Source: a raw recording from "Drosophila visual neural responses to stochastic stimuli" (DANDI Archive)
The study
The authors image neurons of the motion-detection circuit in the optic lobe of living fruit flies viewing visual stimuli. They alter ion channel expression in single cell types to ask how the timing of inputs to the direction-selective T4 and T5 cells sets the speed tuning of motion detection.

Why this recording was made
It is one of many in the collection, from a female control fly with no manipulation listed (Mi4_GC6f). Mi4 neurons, inhibitory medulla inputs to T4, carry GCaMP6f (brighter when calcium rises; 930 nm excitation). One grey-scale fluorescence panel; no label names the structures. The clip runs 0 to 59.69 s, 195 frames, each averaging 4 raw frames (9051-9830 of 11577), about 0.31 s apart. Times assume the stated 13 Hz; the series header says 3 Hz, taken to be an error. The scale and the stimulus shown during the clip are not stored. Frames appear already motion-corrected, which can leave black margins or jumps; 1 px smoothing, fixed contrast, gamma 0.9, enlarged 2x; no bleaching correction. Horizontal stripes or uniform flicker are probably stray stimulus light. The clip was not chosen for its content and may be uneventful.

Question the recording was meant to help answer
How does calcium in Mi4 neurons of unmanipulated flies vary over time during visual stimulation, and where?

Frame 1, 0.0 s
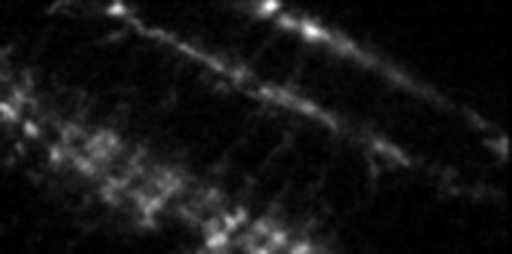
Mi4 neurons repeat column by column through the fly's medulla, so neighbouring cells sample neighbouring points in visual space. In other work each Mi4 has arbors in distal and proximal medulla layers joined by a thin neurite. It depolarises to local brightening with slow, sustained kinetics and releases GABA onto T4 dendrites in layer M10. This delayed inhibition, set against faster excitation from other inputs, helps T4 prefer one direction and a range of speeds. The study alters channels in single cell types to shift such timing; this control fly shows how Mi4 calcium behaves without that change.

The GCaMP6f-expressing neurites form a broad, punctate band and two thinner strands roughly parallel to it, with faint fibres crossing the gap between the band and the nearer strand. The band is probably a layer of Mi4 arbors and synaptic boutons from many columns, and the crossing fibres their columnar neurites. Which layer it is, and whether the strands are other layers or another labelled cell type, cannot be told here. The brightest patches, in the band and along the outer strand, could hold more calcium or simply more indicator or membrane, so this single frame gives only a starting level, not a response.

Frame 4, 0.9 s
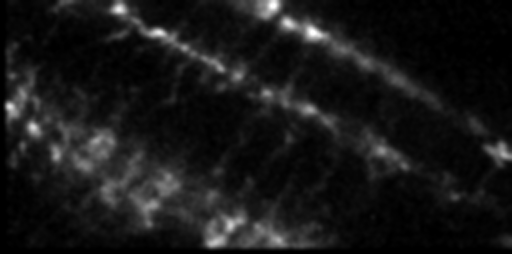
Two separate groups of Mi4 arbors brighten together, an early candidate for a visually driven calcium rise, although the brain also moves slightly. The branched arbor at the far end of the outer strand and a beaded stretch near the opposite end of the middle strand both more than double in brightness within 0.9 s. Meanwhile the outer strand's brightest bouton is steady and the punctate band changes by only a few percent. Because neighbouring Mi4 cells view neighbouring points in space, such local rises could mark the columns a stimulus reaches.

Focus probably contributes, because the outer arbor changes from a blurred wedge to distinct branches while the motion-corrected image shifts. The rise is already under way when the clip opens, so its trigger is not seen. A faint fibre now runs from the branched arbor toward the middle strand. It hints that both strands hold arbors of the same columnar cells, as expected for Mi4, but one fibre does not settle the strands' identity.

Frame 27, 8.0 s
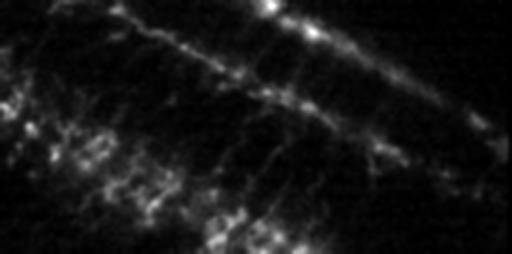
The raised Mi4 signal lasts about four seconds and then decays, much as a slow, sustained visual response would. The outer arbor and the beaded stretch of the middle strand stay high to about 5 s, lose roughly half their rise in the next second or so, and are low by 8.0 s, with the arbor a dim wedge. The middle strand's outermost bouton also falls by about half, a little later. The timing offers a clue: near 5.2 s the stray stimulus light outside the tissue changes from irregular fluctuation to a steady, finely striped pattern, probably an active stimulus giving way to a static screen.

Movement still contributes. A side margin cuts into the arbor from about 7 s and the neighbouring bouton rises and falls on its own, peaking near 5 and 7 s. Yet both groups keep fading from 5.8 to 6.8 s while the image edges stay nearly still, so movement alone explains the decay less well. The punctate band changes by under a tenth. Fine fibres between the middle strand and the band now stand out, strengthening the case that columnar neurites link these layers.

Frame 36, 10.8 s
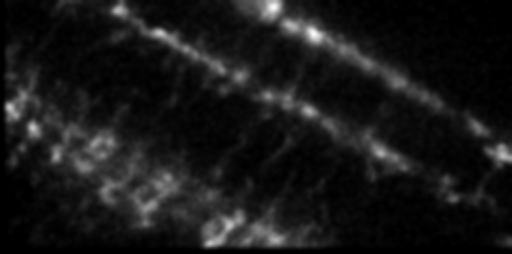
Mi4 arbors at both ends of the field brighten again, probably in part as a calcium response to a change on the screen. The outer arbor and the beaded stretch of the middle strand reach their lowest level and stay there to 10.2 s. Both then rise together, more than doubling by 10.8 s. The stray stimulus light returns from its steady pattern to irregular fluctuation at about the same moment, near 10 s, so a visual trigger fits better than a chance drift.

The brain moves as well. The arbor regains its branches and its fibre toward the middle strand while the motion-corrected image gains empty margins, and the outer strand brightens over much of its length. A dim rounded patch, possibly a cell body, appears beside the brightest part of the outer strand, and the punctate band and several columnar fibres blur slightly. Focus must therefore add to the signal, and movement triggered by the same stimulus could mimic part of a response. The band itself changes by only a few percent.

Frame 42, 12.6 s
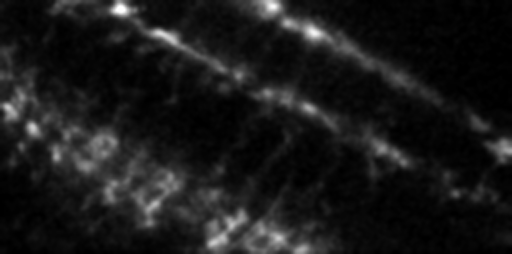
The beaded stretch of the middle strand now holds a raised, sustained signal while the outer arbor falls back, so the two no longer share a single movement effect. The stretch climbs to about four times its earlier level by 11.7 s and eases only slightly by 12.6 s. The outermost bouton beside it doubles and stays bright. Such a quick rise to a plateau, while the stray stimulus light keeps fluctuating irregularly, would suit Mi4's slow, sustained calcium response.

The outer arbor's fade looks more like movement. It is sharpest and brightest near 11.4 s, then blurs and loses almost half its brightness by 12.6 s as the empty image margins disappear and the possible cell body fades with it. Fine side branches also sharpen beside the middle strand's beads at 11.4 to 11.7 s, so focus may exaggerate the rise there. The punctate band brightens by less than a tenth and regains detail.

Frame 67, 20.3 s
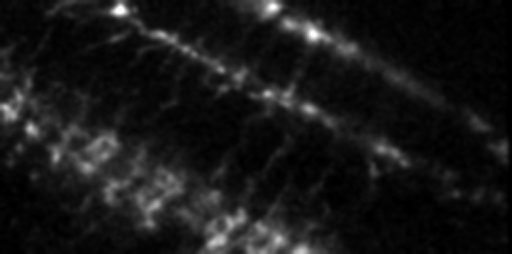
The Mi4 signal again outlasts its rise by several seconds and then falls as the screen probably changes, repeating the earlier sequence. The beaded stretch of the middle strand holds a plateau to about 15 s, and the outer arbor and its fibre stay clear. Near 15.2 s the stray stimulus light becomes steady and finely striped for the second time, and both groups fade over the next two seconds, the arbor to a dim wedge. This supports a sustained visual response that ends with the active stimulus.

The match is imperfect. The beaded stretch brightens again from 17.8 to 18.8 s and fades by 20.0 s without the arbor, while the light stays steady and an upper image margin appears. That second rise is probably movement, although spontaneous activity is possible. The middle strand's outermost bouton dips near 16.9 s, recovers by 18.8 s and dims once more. The bouton beside the arbor peaks near 16.0 s. A fibre from the middle strand toward the outer strand is clear at 20.3 s, supporting columnar continuity between these layers. The band changes by a few percent.

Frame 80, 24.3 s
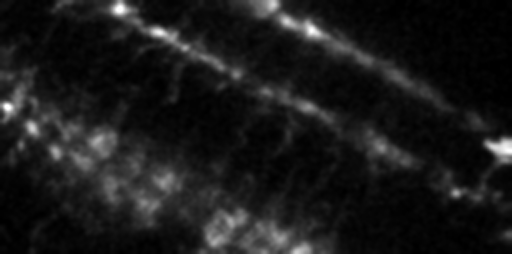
Mi4 arbors in two places brighten for the third time as the stray stimulus light turns irregular near 20.2 s, making a visually driven calcium rise the likelier reading. From 20.9 to 23.7 s the outer arbor more than doubles, with its fibre and the beads where that fibre meets the middle strand. The beaded stretch at the middle strand's opposite end rises over the same seconds, by about half. The outer strand's brightest bouton stays steady and the band barely changes. If the arbor, fibre and beads belong to one Mi4 cell, their slow shared rise fits its sustained kinetics. A small tilt could still add to it, since the arbor also gains definition.

The final jump by 24.3 s is mostly movement. The arbor becomes much brighter but changes outline, and more of it enters view as the image edge shifts. At the same time the band blurs and several columnar fibres fade, so this last brightening cannot be read as calcium entry.

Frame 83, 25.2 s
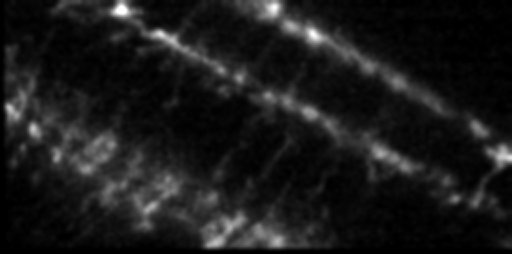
The Mi4 signal stays raised while the fly's brain shifts back, and most of the change within this second is movement. The outer arbor is brightest at 24.6 s as a solid wedge. By 24.9 s it shows distinct branches and has begun to dim, while the neighbouring bouton and the stretch of outer strand beyond it brighten and sharpen. Beads and side branches reappear along the middle strand, and the band's blurred patches resolve into looped, lacy arbors. So many parts gaining detail together, as the image margins shift, supports reading the jump by 24.3 s as movement.

Beneath these changes the beaded stretch of the middle strand keeps the high level it reached after the stray light turned irregular, and the beads at the foot of the arbor's fibre stay bright. That persistence suits a sustained Mi4 response. Thin fibres now cross both gaps between layers, adding support for columnar neurites linking them, although none can be followed through all three.

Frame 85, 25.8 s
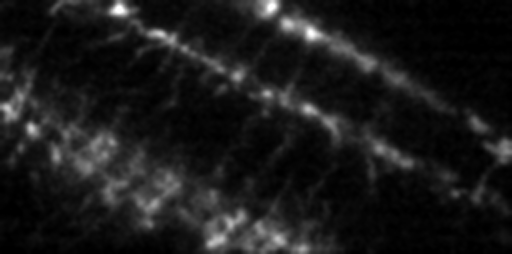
The Mi4 arbors begin to dim as the screen probably becomes static again, for the third time in this clip. The stray stimulus light turns steady and striped at about 25.2 s. By 25.8 s the outer arbor has lost almost half its brightness, the nearby outer strand and the bead at the foot of the arbor's fibre about a third, and the beaded stretch of the middle strand about a sixth. A fall in calcium starting when an active stimulus stops would produce this shared decline, and GCaMP6f can report one over this time.

Movement adds to it, because the empty image margins disappear by 25.8 s and the arbor dims faster than its fibre, which hardly changes. The arbor roughly keeps its branched outline. Farther along, a hooked branch sharpens on the middle strand and thin fibres cross most of the gap to the outer strand, further supporting columnar neurites linking these two layers. The band's lacy arbors keep their pattern and nearly their brightness.

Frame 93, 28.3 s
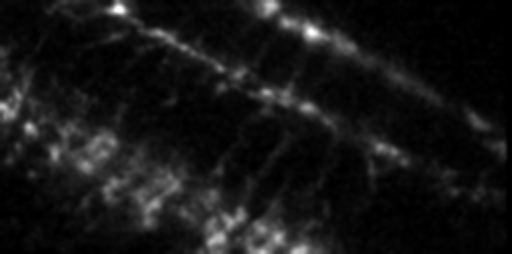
The Mi4 signal decays toward its resting level, as expected if calcium clears after a sustained response. The outer arbor and the bead at the foot of its fibre reach a low level by 27.1 s. The beaded stretch of the middle strand falls more slowly and is still declining at 28.3 s. The stray stimulus light stays steady throughout. The middle strand's outermost bouton instead brightens until about 27.4 s before easing, so its time course differs from that of its neighbour, and the outer strand's brightest bouton holds steady.

The brain has also tilted slightly. A side margin cuts into the arbor, the stretch of outer strand beyond the brightest bouton loses its beads, and the hooked branch fades, while fine neurites between the middle strand and the band sharpen from 26.2 s. One can now be followed almost from the middle strand to the band, the best evidence so far that columnar neurites join these layers. Part of the dimming near the outer arbor is therefore focal. The band changes by a few percent.

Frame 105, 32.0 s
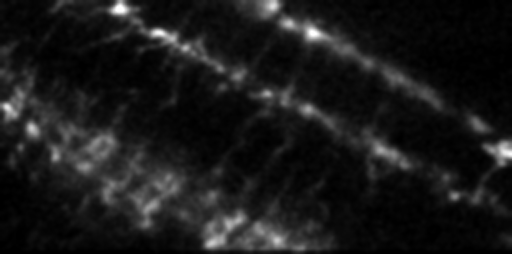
Mi4 arbors at both ends of the field brighten for the fourth time, again just as the stray stimulus light turns irregular near 30.3 s. Before that, the beaded stretch of the middle strand reaches its low point around 29.5 s and its outermost bouton loses about two fifths of its brightness, while the outer arbor stays a dim, cut-off wedge. From 30.5 s the arbor and the beaded stretch rise together, and by 32.0 s the arbor has tripled and the stretch has more than doubled. The arbor's fibre and foot beads join from 31.4 s. A calcium rise in a subset of Mi4 columns, beginning when an active stimulus starts, explains the repeated timing best.

Movement accompanies it. The side margin disappears, more of the arbor enters view with clear branches, side branches sharpen on the middle strand, and the nearest band arbors lose their clear loops. The size of the rise therefore cannot be read as calcium alone. The band itself brightens by less than a tenth.

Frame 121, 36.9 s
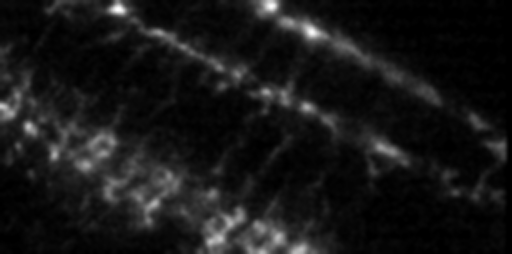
The Mi4 response, if that is what it is, holds for about three more seconds and then decays, and the two arbor groups separate in time. The beaded stretch of the middle strand stays at its plateau to 35.4 s, then loses half its signal by 36.9 s. Its fall begins as the stray stimulus light becomes steady near 35.4 s, the fourth such match. The outer arbor peaks near 32.3 s and its fibre and foot beads near 32.9 s. The arbor fades from about 33.5 s, well before the light changes, while its fibre stays fairly bright to 35.7 s.

That earlier fade is probably partly movement. The lower margin disappears by 35.4 s, and from 36.0 s a side margin cuts into the arbor. The punctate band also brightens by roughly a tenth and falls back, a small change across several columns that either shared calcium or focus could cause. Meanwhile band arbors sharpen into loops and columnar neurites clear. The middle strand's outermost bouton, brightest at 35.1 s, dims by only about a quarter.

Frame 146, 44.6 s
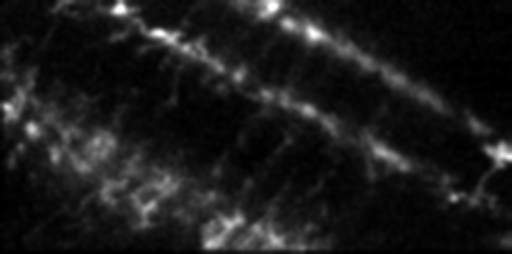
The Mi4 arbors sit at rest and then brighten for the fifth time, close to another probable change on the screen. The beaded stretch of the middle strand and its outermost bouton fall to a low by 38.5 to 40.3 s while the stray stimulus light is steady. The light turns irregular near 40.5 s. The outer arbor rises at 40.6 s and doubles by 41.2 s, the beaded stretch doubles between 40.3 and 42.2 s, and both then hold a plateau for two seconds. The arbor's fibre and a bead near its foot climb with them. Such a rise to a plateau fits Mi4's sustained response to an active stimulus.

The image edges change at 40.6 s as the side margin disappears, so movement could add to the onset, but the plateau lasts while the band's loops stay sharp. By 44.6 s both groups step up again as the loops blur and columnar neurites fade, which is more likely a focal shift. The bouton beside the arbor dims to 43.1 s before recovering, unlike its neighbours. The band rises by a few percent.

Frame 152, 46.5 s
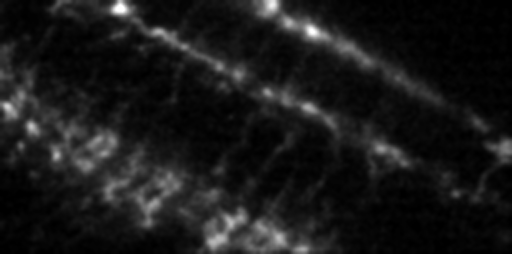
The Mi4 signal starts to decay for the fifth time as the stray stimulus light turns steady near 45.4 s. The outer arbor is brightest at 44.9 to 45.2 s and then loses more than half its brightness by 46.5 s. The bead near its fibre's foot and the nearby outer strand fade with it. The beaded stretch at the middle strand's opposite end falls by about two fifths over the same time. A shared decline over about a second, in arbors far apart and timed to the screen, suits falling calcium after a sustained response.

The brain moves as well. The arbor's sharp points blur by 46.2 s while its fibre partly clears again, the lower margin disappears by 46.5 s, and the band arbors sharpen into loops. A curved neurite clearly leaves the middle strand toward them. The middle strand's outermost bouton stays bright, or rises slightly, so its signal does not follow that of the neighbouring stretch. The band changes little overall.

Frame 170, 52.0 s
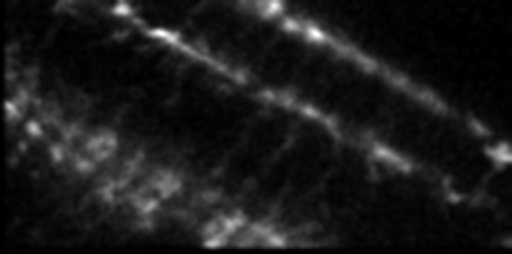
The Mi4 arbors finish decaying and then brighten for the sixth time, again near a probable stimulus onset. The outer arbor and its fibre are weakest around 49.2 s, and the beaded stretch of the middle strand is lowest near 49.8 s, about four seconds after the stray stimulus light turned steady. The light becomes irregular again near 50.4 s. The beaded stretch rises from 50.5 s and the arbor from 50.8 s. By 52.0 s each is about three times its resting level, with the arbor branched and its foot bead bright. The repeated order, light change first or together with the rise, makes a visually driven calcium response in these columns more plausible than unrelated drift.

Movement is locked to the same events. A side margin cuts into the arbor during the dim period and disappears as it brightens, and by 52.0 s the band loops blur, columnar neurites fade and other margins return. The size of the response therefore stays uncertain. The band rises by about a tenth.

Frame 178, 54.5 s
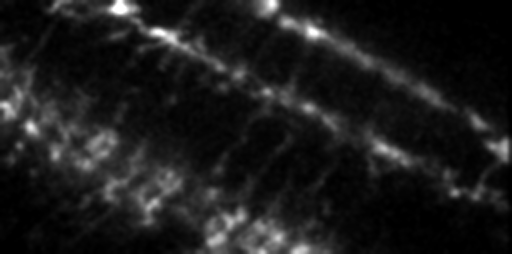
The beaded stretch of the middle strand holds its raised level throughout, consistent with a sustained Mi4 response while the stray stimulus light stays irregular. Its outermost bouton brightens by more than half, and the stretch is still at its plateau at 54.5 s. The outer arbor behaves differently: it stays bright to 53.5 s, dims by 54.2 s and is cut by the side margin at 54.5 s. Its fibre and the beads at the fibre's foot instead grow brighter, so these parts do not share the decline that falling calcium in one cell would predict, and the arbor's dimming is mostly movement.

Side branches on the middle strand come, smooth out and return between 52.9 and 54.5 s. By 54.5 s the band's loops and columnar neurites are also clear. Branches and loops being sharp together shows that a simple two-state tilt does not explain the signal; depth and motion blur probably vary too. Fine fibres meet the middle strand from both sides, further suggesting columnar continuity. The band stays slightly raised.

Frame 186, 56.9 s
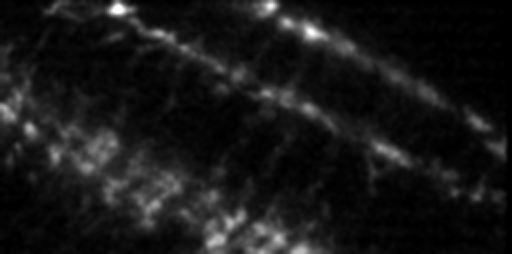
The Mi4 signal decays for the sixth time, just after the stray stimulus light turns steady near 55.5 s. The beaded stretch of the middle strand is at its brightest to 55.1 s, then loses half its brightness by 56.9 s, its side branches fading with it. This timing matches the earlier declines and supports calcium falling after an active stimulus ends. The outermost bouton dims by only about an eighth, so neighbouring boutons again differ.

The outer arbor has already faded to a low level by 55.4 s, before the light changes, as the side margin cuts into it, while its fibre stays bright to 55.4 s and then weakens. The bouton beside it peaks at 56.0 s. By 56.9 s neurites between the middle strand and the band have faded too, and a nearby band loop has lost its clear centre, so depth or motion blur contributes. At 54.8 s a thin fibre nearly spans the gap between the two strands, again suggesting columnar continuity. The band returns toward its resting brightness.

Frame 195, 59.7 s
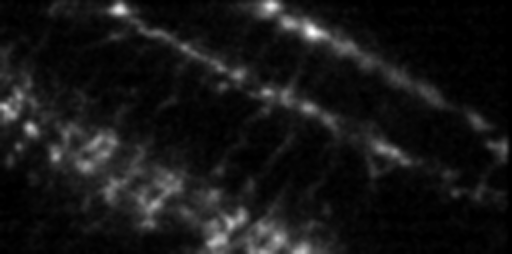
The Mi4 arbors settle back to rest as the clip ends, with the screen probably still static. The beaded stretch of the middle strand loses another third and flattens near its low level by about 58.5 s. The outermost bouton beside it falls more slowly, by about a quarter, and the process beyond it fades. The outer arbor, cut by the side margin, stays dim. The stray stimulus light remains steady, so this is the quiet end of the sixth raised period.

Small, brief movements of the brain continue. By 57.2 s a nearby band loop regains its open centre and neurites between the middle strand and the band reappear; the loop blurs again around 58.5 to 58.8 s and clears by 59.1 s. Such a quick return of the same shape is focal. Neurites now leave the middle strand toward both neighbouring layers, fitting columnar continuity. The band stays near its resting brightness. The slow decline, spread over several seconds and differing between boutons, is what clearing calcium would give, but a shared focal drift cannot be excluded.

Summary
Mi4 neurons repeat through the medulla's columns. In other work they are inhibitory, respond to brightening and have slow, low-pass kinetics suited to delayed inhibition of T4 [PMC8891015, PMC5582866]. Here their GCaMP6f-labelled neurites form a punctate band and two thinner strands, joined by fine processes that are probably columnar neurites. None can be followed through all three, so the layers remain unidentified.

Two places change most: the branched arbor at the end of the outer strand, with its fibre and foot beads, and a beaded stretch at the opposite end of the middle strand. Both brighten about every 10 s, from near 0, 10, 20, 30, 40 and 50 s. The beaded stretch holds a plateau to about 5, 15, 25, 35, 45 and 55 s and then decays; the arbor sometimes fades earlier. The stray stimulus light alternates on the same cycle, irregular while they are bright and steady while they decay. Calcium responses to an intermittent stimulus are therefore likely. The brain also shifts on much the same cycle, so focus and image margins add to the changes, especially at the outer arbor.

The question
The movie gives a partial answer. Mi4 signal probably varies with the stimulus in some columns. In the beaded stretch it rises to half within about 0.7 to 1.4 s of the screen change, stays two to four times its resting level for several seconds, and usually halves within 1.0 to 1.5 s afterwards. The light cycle accounts for more of this stretch's variation than the visible image shifts do (roughly 80% against 50%), but for the outer arbor the two do equally well. The outer strand's brightest bouton stays within a few percent. The band rises by about 1 to 14% during the raised periods, too little to separate from focus. The cycle is inferred from stray light, what was shown is unknown, and there is no calcium-independent reference, so true amplitudes and kinetics remain uncertain.

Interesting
1. Brain movement follows the same 10 s cycle. Flies can move their retinas to follow visual motion [PMC10103069], so the stimulus might trigger muscle activity that shifts the optic lobe as well as a neural response. Confidence is high in the shared cycle and low in its cause; the period depends on the assumed frame rate. Co-imaging a calcium-independent red label and filming the fly, aligned to the stimulus log, would test it.

2. Signal rises near both ends of the middle strand and outer strand while their central parts barely change. This could be retinotopy, with the stimulus reaching only some columns, or a curved layer moving through focus. Confidence in either is low. Mapping receptive fields or imaging a small volume would separate them.

3. The beaded stretch brightened without the arbor near 18.8 s while the light was steady. Spontaneous activity is possible, movement more likely. Repeating the test in darkness with a red reference would help.

4. The band's puncta resolve into loops with dark centres, as at 46.5 s. Mi4 terminals might surround unlabelled partners within a column. The shape is fairly certain, the meaning speculative. Single-cell labelling, a T4 or column marker, or connectome comparison would test it.

